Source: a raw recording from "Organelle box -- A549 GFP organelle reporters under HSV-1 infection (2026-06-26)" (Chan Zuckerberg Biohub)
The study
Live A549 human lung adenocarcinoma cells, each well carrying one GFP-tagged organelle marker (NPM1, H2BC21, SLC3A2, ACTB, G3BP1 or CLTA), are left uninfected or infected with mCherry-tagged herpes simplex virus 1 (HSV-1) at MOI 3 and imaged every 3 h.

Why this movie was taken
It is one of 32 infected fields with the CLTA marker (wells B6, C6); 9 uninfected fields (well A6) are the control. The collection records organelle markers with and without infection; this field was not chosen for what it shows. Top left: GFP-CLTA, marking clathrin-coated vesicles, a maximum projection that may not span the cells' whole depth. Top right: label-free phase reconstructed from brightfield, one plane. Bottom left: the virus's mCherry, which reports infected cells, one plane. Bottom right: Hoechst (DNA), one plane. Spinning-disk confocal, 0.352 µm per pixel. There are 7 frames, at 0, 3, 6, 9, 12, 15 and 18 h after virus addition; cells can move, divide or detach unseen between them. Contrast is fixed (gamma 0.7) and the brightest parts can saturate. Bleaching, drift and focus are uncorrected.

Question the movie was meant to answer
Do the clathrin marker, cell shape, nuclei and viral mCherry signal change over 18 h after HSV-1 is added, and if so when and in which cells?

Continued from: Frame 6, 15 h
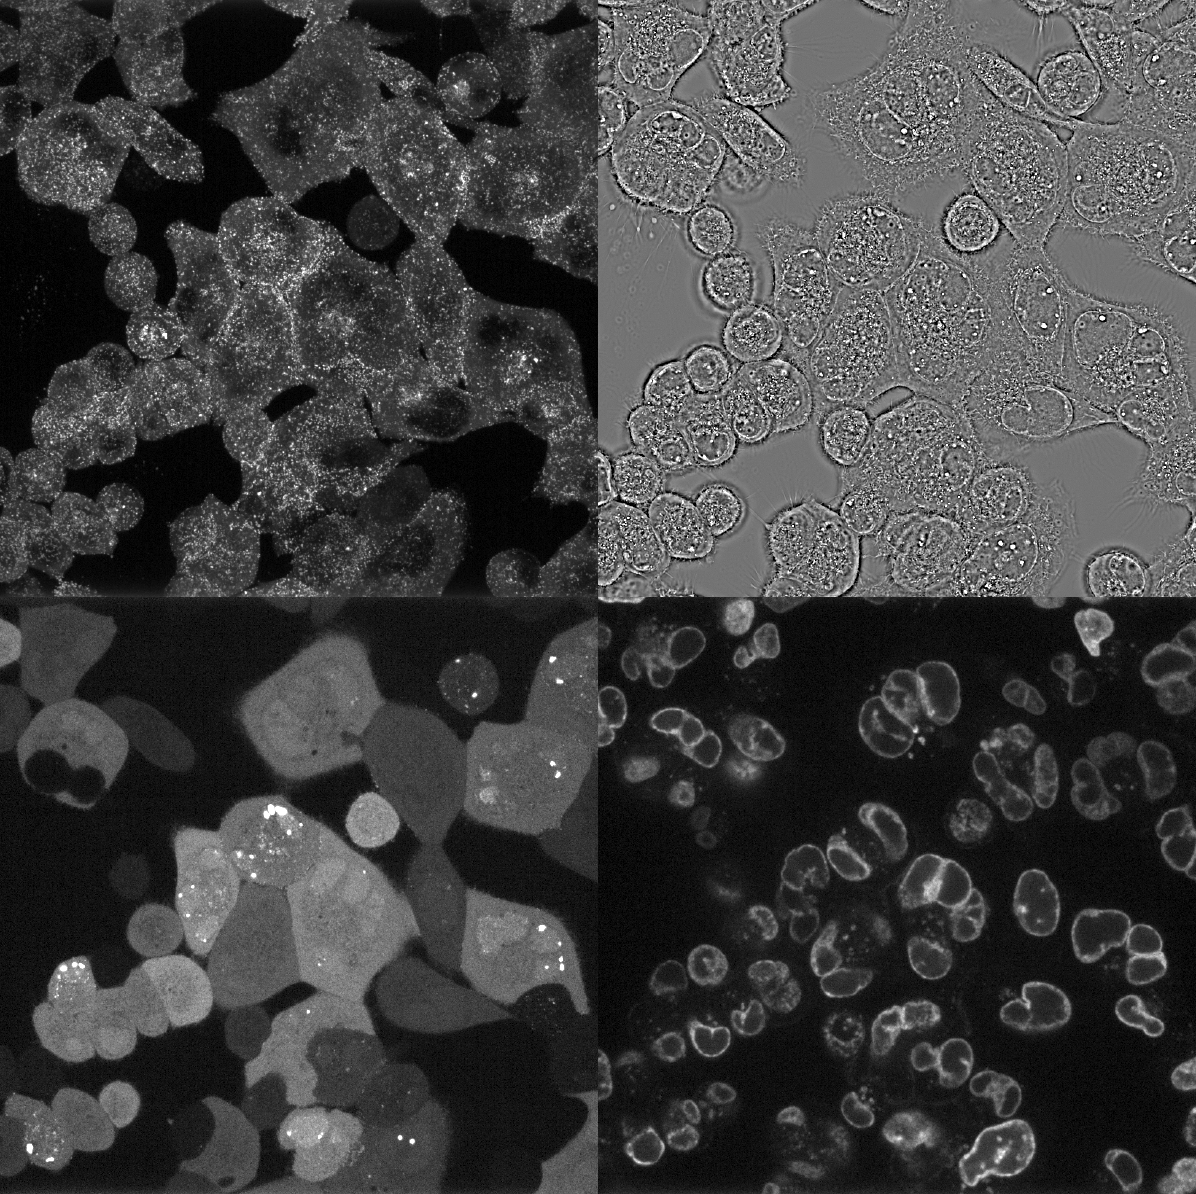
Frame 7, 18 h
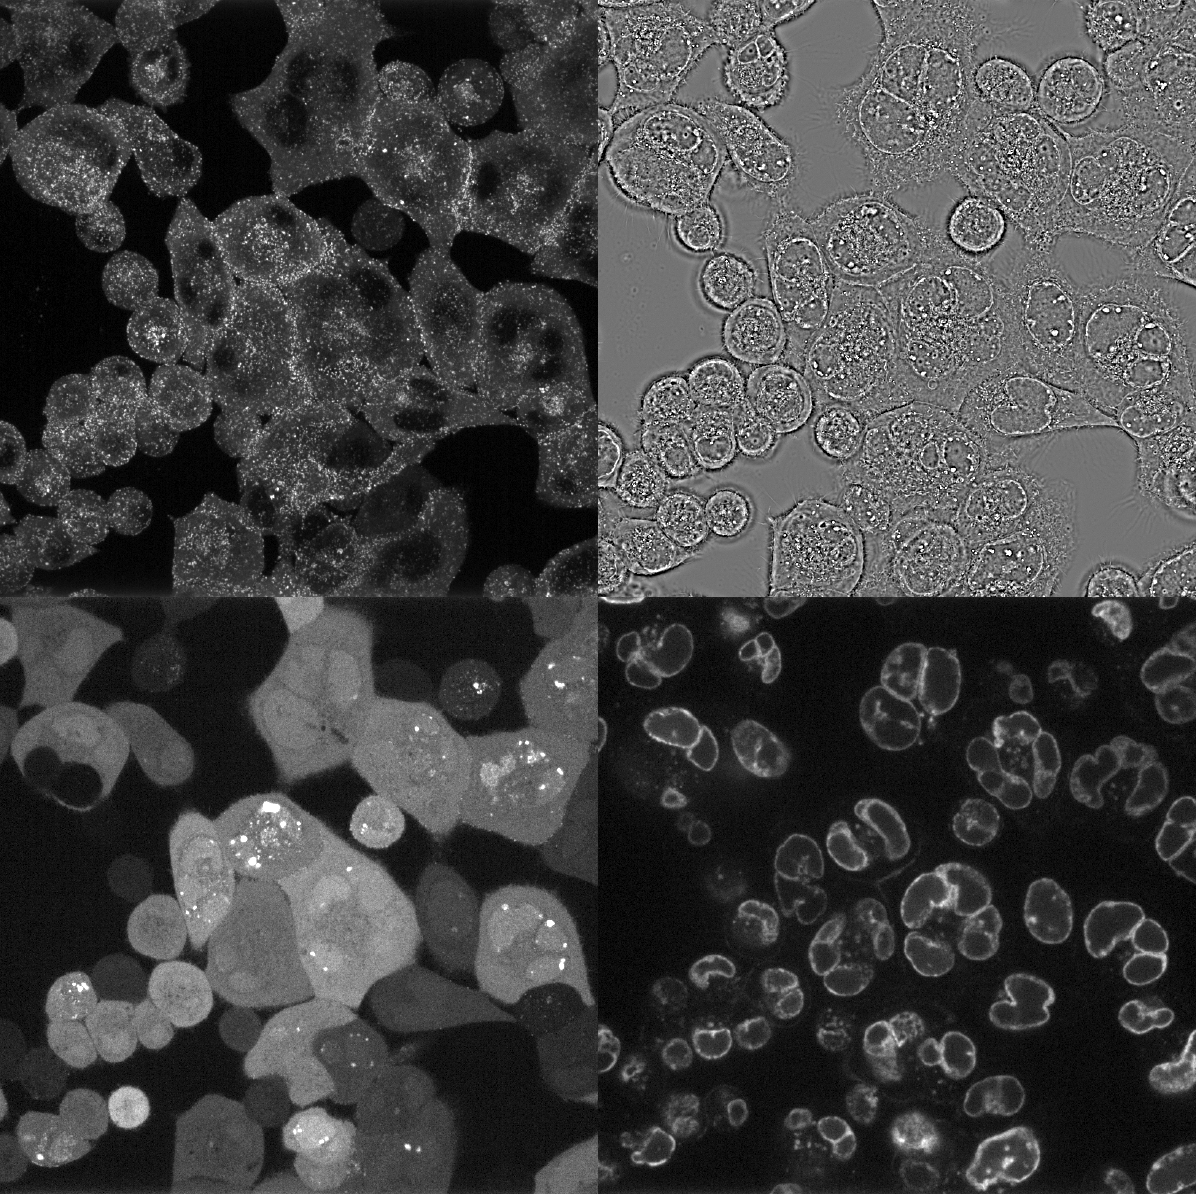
Infection is still advancing at 18 h, with late-infected cells catching up while most remain attached. The merged cell in the upper island has more than doubled its mCherry and gained puncta, so its modest signal at 15 h was the start of productive expression; mCherry is still even across it and four hollow nuclei sit in a ring, as expected of one shared cytoplasm. Its neighbour and the bright round cell have also gained puncta. In these cells viral protein accumulates, as capsid clusters or aggregates, after diffuse expression, although others had puncta from their first detectable signal.

Several nuclei now hold more mCherry than their cytoplasm, with DNA along their rims, consistent with enlarged replication compartments. Some rounded cells remain very dim but lie above background; they may be infected late or expressing poorly, or overlie brighter neighbours.

The cluster in the lower-left island has resolved into rounder cells, probably through weaker adhesion and cortical contraction, while large infected cells elsewhere stay spread. GFP-CLTA puncta persist even there, but central clusters in the multinucleate cell and its right-hand neighbour have dispersed further, losing about 10-20% of their contrast since 15 h. Uninfected cells still hold compact juxtanuclear clusters at this age, so infection, directly or through the shape change it brings, seems to redistribute clathrin-bearing membranes rather than abolish coats.

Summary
Clathrin coats form at the plasma membrane, trans-Golgi and endosomes. HSV-1 remakes the nucleus and draws on those same membranes for its envelope. At 0 h these A549 cells formed a flat sheet with GFP-CLTA puncta and many juxtanuclear clusters. By 3 h cells had moved and some had raised borders, but none had detectable mCherry. Viral expression was clear in two cells by 6 h, covered about half of the cell area by 9 h and about four-fifths by 12 h, probably mainly from the original inoculum. Host DNA became rim-weighted in about one nucleus in six by 6 h, one in three at 9 h and seven in ten at 18 h, as expected if replication compartments push chromatin outward. Small gaps opened by 6 h and the sheet broke into islands by 9 h; open area levelled off from 12 h. Some cells rounded, others stayed spread, and two neighbours apparently fused between 12 and 15 h. Viral protein built up in nuclei and in large bodies by 15–18 h. Clathrin puncta persisted at near-constant density, while compact clusters became fewer.

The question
The movie, read beside uninfected fields, largely answers it. Viral mCherry rises first at 6 h in two cells, then in most by 12 h, with late cells still brightening at 18 h. Nuclei change from 6 h, some ahead of the reporter, and rims are common at 9 h and dominate at 15–18 h; uninfected nuclei stay almost entirely rim-free and some cells there divide. Uninfected sheets remain flat and close their gaps over 18 h, so retraction and island formation follow infection, even though rounding does not track mCherry level and some cells change before it is detectable. Clathrin changes least: compact clusters per cell area fall by about a third to a half by 15–18 h here and in infected fields from both wells, but show no such sustained loss in uninfected ones. This fits the Golgi dispersal known from HSV-1 infection (PMC5572415), though rounding may contribute. The slight dimming of puncta at 3 h also occurs without virus.

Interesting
1. Viral protein accumulates in two orders. Some faint cells have puncta over hollow nuclei at their first detectable signal, at 6 and 9 h, whereas others are diffuse first and gain puncta later. Cells may differ in incoming genomes or replication timing. If the tag is on a capsid protein, aggregation is another cause: some tagged VP26 proteins form nuclear aggregates that often lack capsids (PMC3432071). I am confident of the pattern, not the cause. Frequent imaging with capsid and replication-protein labels, across MOIs, would test it.

2. One infected cell in the upper-left island contains two rounded, mCherry-free bodies at 15 and 18 h. Both contain DNA, compact in one and fading in the other, and clathrin puncta overlie them. They are therefore more likely engulfed or overlapping negative cells than empty vacuoles. I am sure of the exclusion and the DNA, but unsure whether they lie inside. Z-stacks with membrane and lysosome markers would distinguish these.

3. Infected cells probably fuse. In the upper island two cells with separate outlines at 12 h share one outline, even mCherry and about four nuclei from 15 h, and a field from the other infected well has very large mCherry-filled cells with many nuclei. The central cell, with about four hollow nuclei, was already multinucleate by 9 h, so its origin is unclear, and most adjoining cells keep different mCherry levels, so fusion is selective. I am fairly confident of the merger, less so that overlap is excluded. Mixing differently labelled cells before infection would test fusion.

